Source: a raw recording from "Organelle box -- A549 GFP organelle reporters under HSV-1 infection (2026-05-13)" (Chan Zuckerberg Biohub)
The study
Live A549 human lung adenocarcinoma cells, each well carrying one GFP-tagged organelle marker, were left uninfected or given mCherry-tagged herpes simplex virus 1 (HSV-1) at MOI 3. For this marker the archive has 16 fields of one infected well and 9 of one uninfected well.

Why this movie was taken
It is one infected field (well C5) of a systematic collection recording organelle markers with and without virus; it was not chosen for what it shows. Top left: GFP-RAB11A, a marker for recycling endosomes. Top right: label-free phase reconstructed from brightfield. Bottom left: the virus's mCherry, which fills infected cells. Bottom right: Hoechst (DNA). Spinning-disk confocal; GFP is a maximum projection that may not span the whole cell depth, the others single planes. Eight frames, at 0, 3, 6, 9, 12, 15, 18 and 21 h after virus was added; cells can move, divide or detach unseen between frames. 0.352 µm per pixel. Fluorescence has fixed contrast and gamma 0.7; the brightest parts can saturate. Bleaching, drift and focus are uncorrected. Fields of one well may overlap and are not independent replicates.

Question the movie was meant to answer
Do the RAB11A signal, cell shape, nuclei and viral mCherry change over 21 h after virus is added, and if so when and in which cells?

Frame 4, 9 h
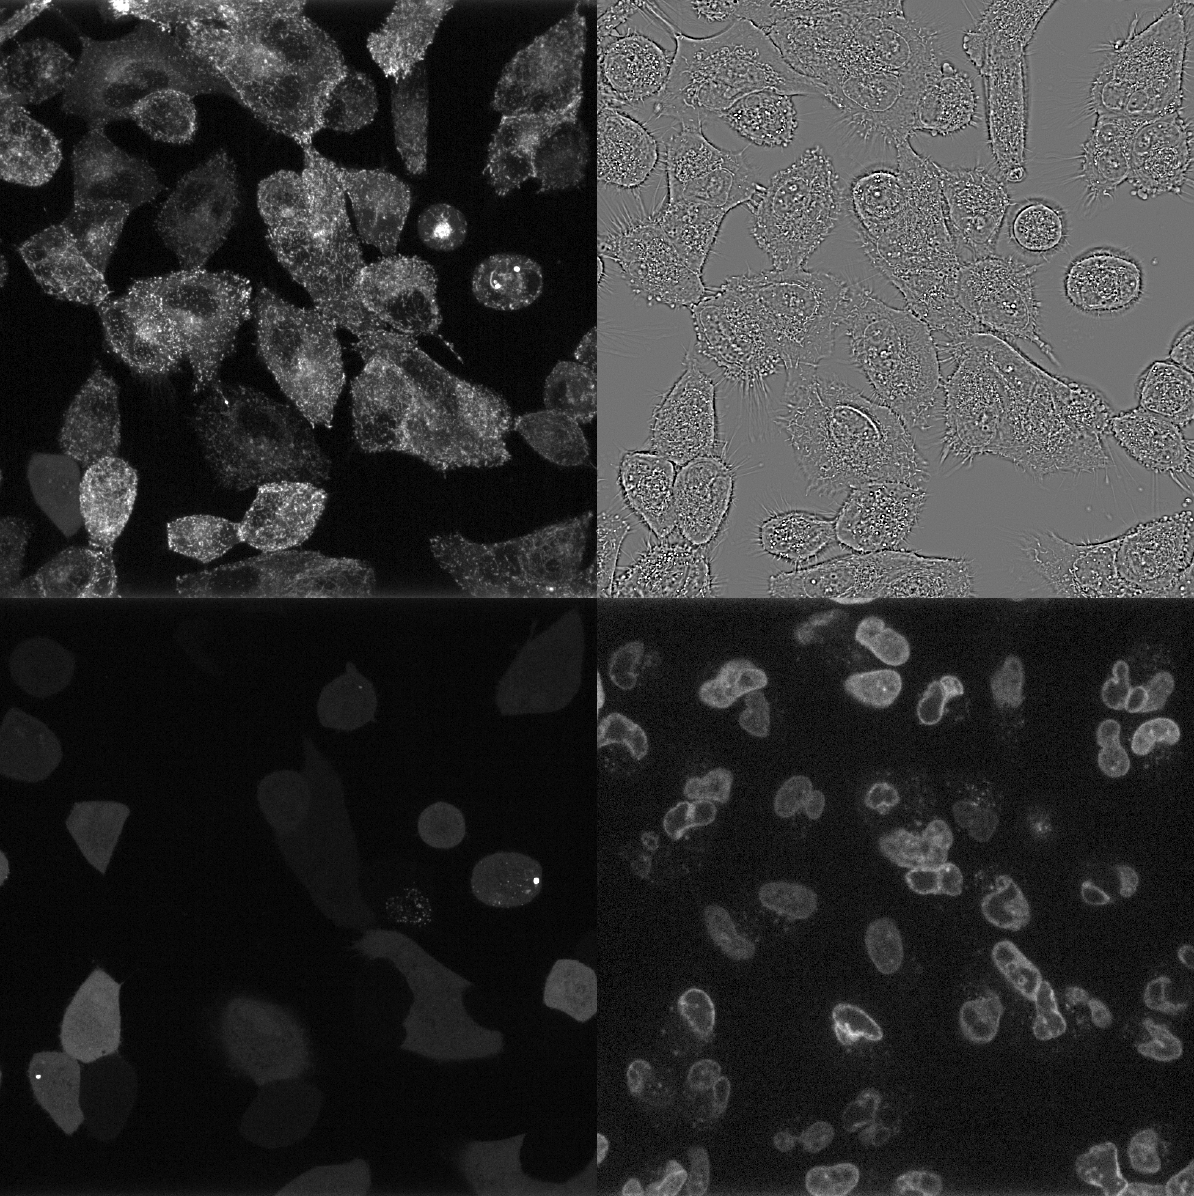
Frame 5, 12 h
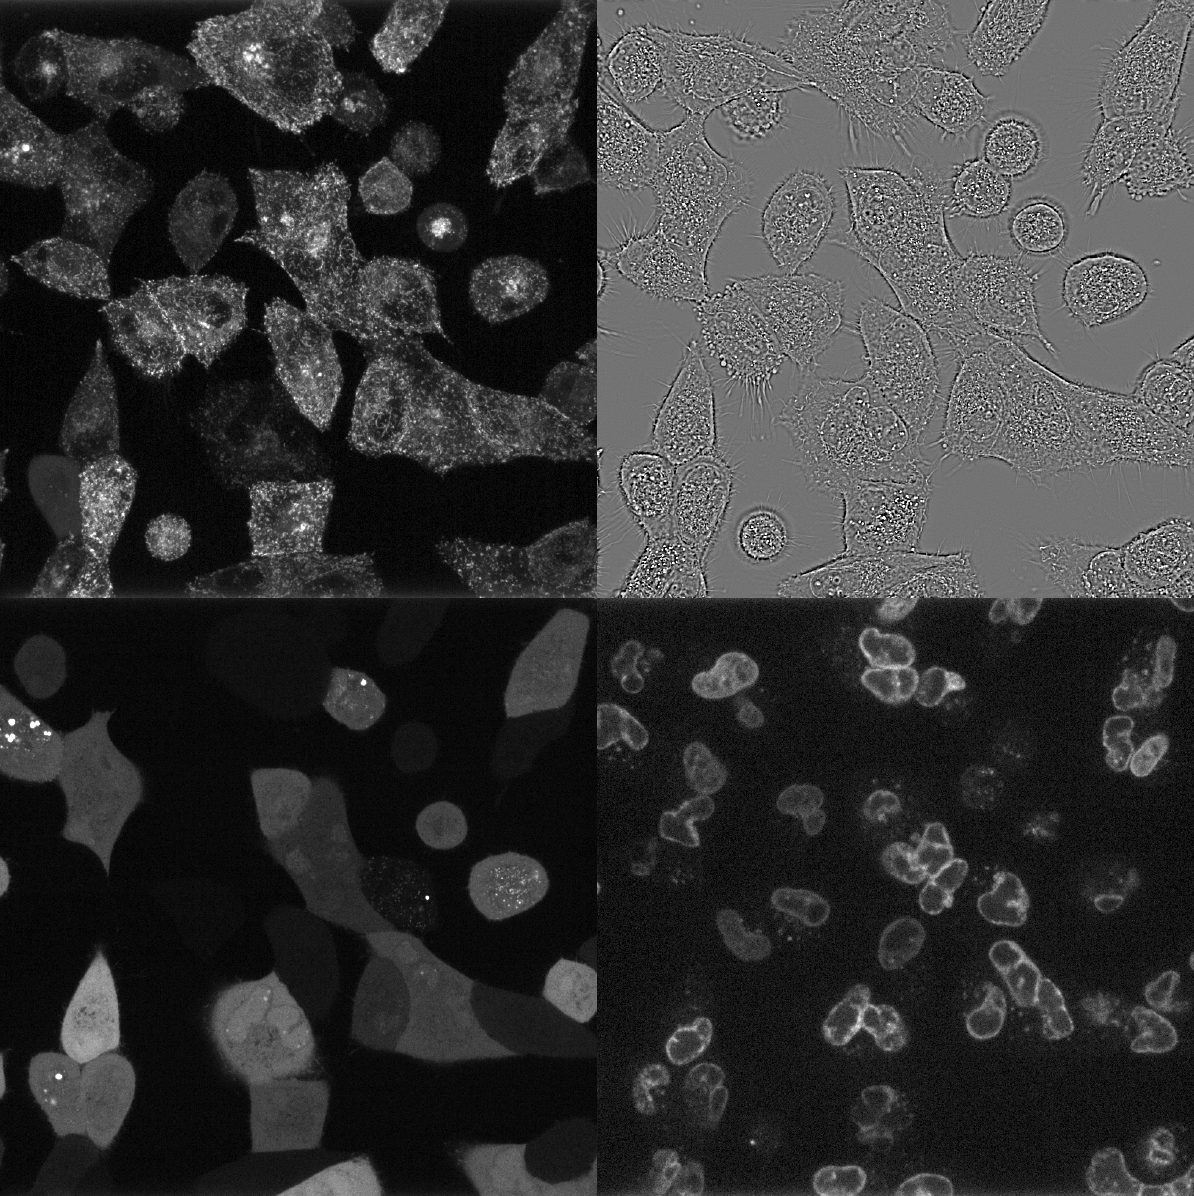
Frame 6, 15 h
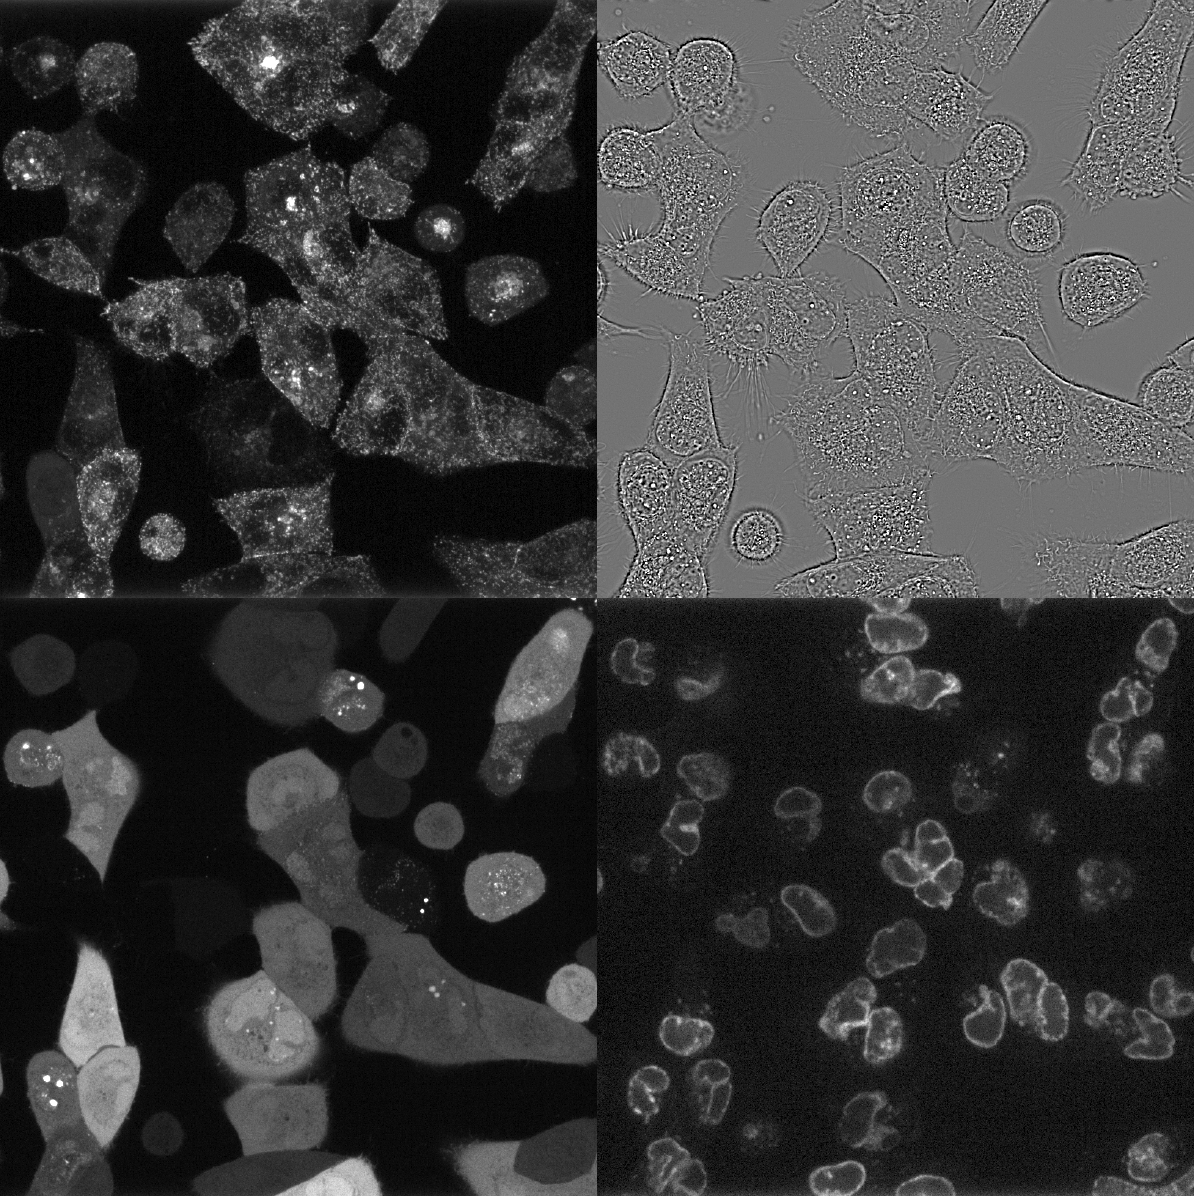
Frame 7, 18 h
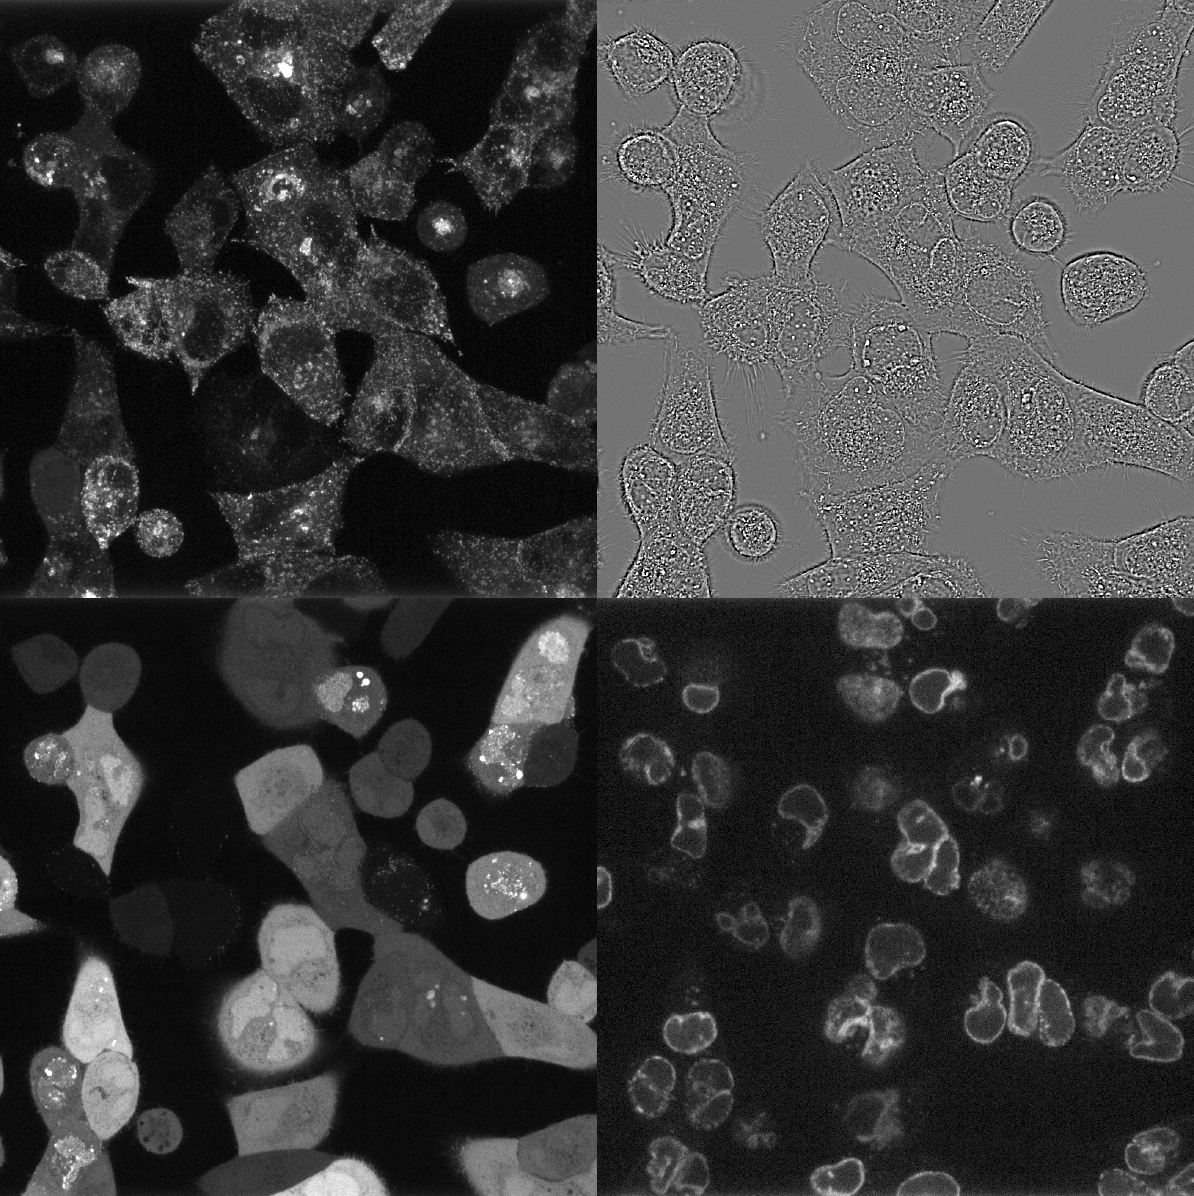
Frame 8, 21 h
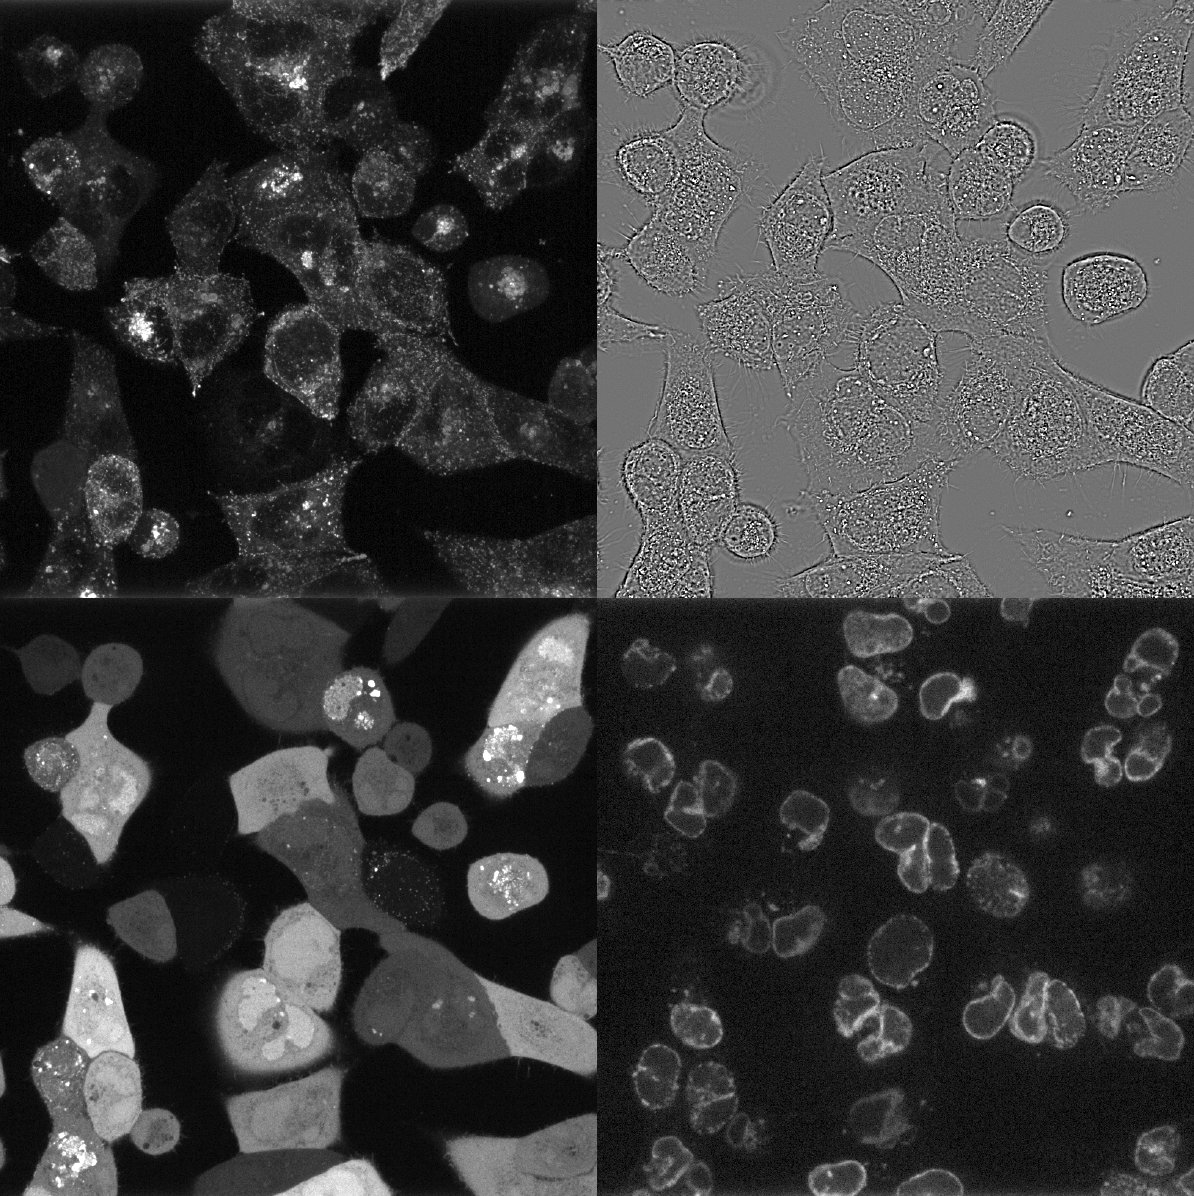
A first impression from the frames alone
Three neighbouring cells converge on one mCherry level, then plateau together while the outer neighbour keeps rising. Seen: clear mCherry steps between these cells at 12 h are gone by 15 h, and the group stays nearly level and matched to 21 h. The outer cell also matched at 15 h but then brightened and regained a sharp boundary. Inference: local cell fusion or a wide cytoplasmic bridge would equalise a soluble reporter in this way, and the outer cell serves as a natural unfused control. The shared plateau is also unexplained. It could mean that the merged cytoplasm limits further viral expression, or that the cells are depleted or dying. Against fusion, RAB11A puncta still line a border between two of the cells, and independent catch-up followed by a common ceiling is possible.

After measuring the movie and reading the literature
Three herpes-infected cells even out, probably by fusing
Between 12 and 15 hours after virus was added, three neighbouring infected cells lost the clear differences in viral red protein between them and stayed closely matched until 21 hours, which is best explained by the cells joining, although no membrane was imaged to prove it.

No membrane dye, photobleaching or closely spaced frames exist here, so fusion cannot be proved. What is seen is one group of three touching infected A549 cells whose viral mCherry became similar and stayed so.

At 12 h the middle cell was 1.8-1.9 times brighter than the left and upper cells. From 15 to 21 h the ratio was about 1.2. Inside nuclei, less affected by thickness, levels went from 9.0, 14.7 and 9.4 to 16.9, 16.6 and 16.6, while neighbouring cells read 34-55. The left-middle step is lost by 15 h; the neck is clearly flat only from 18 h. The group's borders with the outer and bright upper neighbours are sharp at 18-21 h. The outer cell is a warning: it too matched at 15 h, then rose to about 40 with a sharp edge.

I think joining of the three cells is most likely, at 72%. Two of two inner borders stay flat; 8 of 8 other touching control pairs kept at least a 1.8-fold step at 21 h; only 1 of 482 comparison triples stayed matched for three frames. Three further pairs in two of three other infected fields lost a step. The clearest, in field_C_5_13, went from 29.0/10.6 to 26.6/23.1 with total mCherry unchanged. All are one well and were chosen by eye.

Several results go against this. RAB11A still forms a ridge at the left-middle border, as strong as at the unfused outer border, although flanking nuclei exaggerate it. A slope persists through the neck. Mixing alone predicts 9.2, about 14 is seen, and the middle cell never falls, so synthesis continued. Diffuse GFP was uninformative. A supposed fall of the bright partner in field_C_5_11 proved to be disc placement and is withdrawn; that border was still sharp at 18 h.

The mCherry is one plane, so thickness could produce small differences, but not remove two 1.8-fold steps while adjacent borders stay sharp. Saturation is negligible. RAB11A is a maximum projection, which can stack border and perinuclear signal. Only 3 h frames were kept, so order within an interval is unknown.

The plateau is real but unexplained. Eight of 38 other cells are similarly flat, and one merged pair kept gaining signal. I do not claim that fusion limits expression.

The record has no paper and does not mention fusion. The nearest paper opened, PMC5962101, shows HSV-1-infected cells fusing with other infected cells in fixed Vero cultures. What remains new is a live example in A549, not a mechanism.

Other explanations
1. Independent catch-up, each cell then stopping at a similar level: about 22%. For: O matched M at 15 h by chance; 8 of 38 cells plateau alone; the L-M RAB11A ridge persists; new synthesis is required anyway. Against: three touching cells matched over three frames (1 of 482 comparison triples did), in nuclei too. The chance test used all same-field pairs, hand-chosen and not restricted to touching cells or to cells that began unequal.

2. Only L and M fused, U matched independently: included within the uncertainty above; U-M evidence is weaker.

3. Bridge left from division or one cell all along: about 3%. Against: sharp steps at 9 and 12 h.

4. Focus, thickness, bleaching or display: about 3%. Against: neighbouring borders stay sharp and neighbours brighten in the same frames. Thickness may account for small residual differences, not for removing 1.8-fold steps.

5. Plateau from dilution, shutdown or dying cells after fusion: cannot tell, about 10-15%. Two of the three replicate pairs gave mixed answers: total in field_C_5_13 was nearly flat (153.6k to 147.6k, 18 to 21 h) and in the field_C_5_11 round pair it rose.

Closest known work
Nearest: PMC5962101 (passages opened). Same: HSV-1-infected cells fuse, preferring other infected cells in the salubrinal experiments. It reports that mutations in four viral genes give syncytia and that wild-type KOS in Vero formed syncytia only with salubrinal. Differs: Vero, fixed, scored by nuclei per cell at 12-18 h; no live levelling of a reporter.

PMC10675736 (passages opened): clinical strain HB94 forms syncytia strongly, HN19 only in a small portion, by ZO-1 at 24 h. Differs: Vero, fixed, low MOI.

PMC4431828 (passages opened): bulk transfer of soluble fluorescent protein from VZV- and HSV-1-infected cells into axons, attributed to fusion for VZV, with FRAP. Differs: axons.

PMC5676043 (searched within): live single-cell HSV-1 imaging; no relevant passage found.

PMC10892784, PMC10535440, PMC12499918 (openings only): hyperfusogenic or syncytial variants.

Left as new: only a live, unlabelled-membrane example of reporter levelling between already infected A549 cells. No new mechanism.

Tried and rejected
Withdrawn from my first draft
- I wrote that a bright cell in field_C_5_11 fell 48 to 38 while its partner rose, as expected of mixing. Splitting that pair at its border gives a bright-side core mean of 40.9, 48.7, 46.3 at 12, 15, 18 h and an integral of 86.6k to 82.8k from 15 to 18 h. The fall came from disc placement. The border was still sharp at 18 h (0.63) and softened only by 21 h (ratio 1.29, sharpness 0.28).
- I wrote that both steps vanish in the same interval and that the U-W border "never closes" as an exclusion. The neck is clear only by 18 h, and U-W and M-O both softened at 15 h.

Weak replicates
- field_C_5_11 neck pair: end ratio 1.05 at 18 h and 1.15 at 21 h, but sharpness 0.48, 0.26, 0.45.
- field_C_5_13 pair: 15 h dim disc read 11.5 against a profile of 23.1; one 18 h profile crosses a bright nucleus (0.67).
- field_C_5_1 wide pair: ratio 1.17 then 1.28, not counted.

Other
- Two of the 8 control borders had sharpness as low as 0.44-0.56 at 21 h, so sharpness alone does not separate the classes; the ratio does.
- Borders were chosen by eye, not from a blind census.
- Automatic area segmentation leaked and was replaced.
- Misplaced O disc at 18 h in checks, and the big-round 21 h disc in a check.

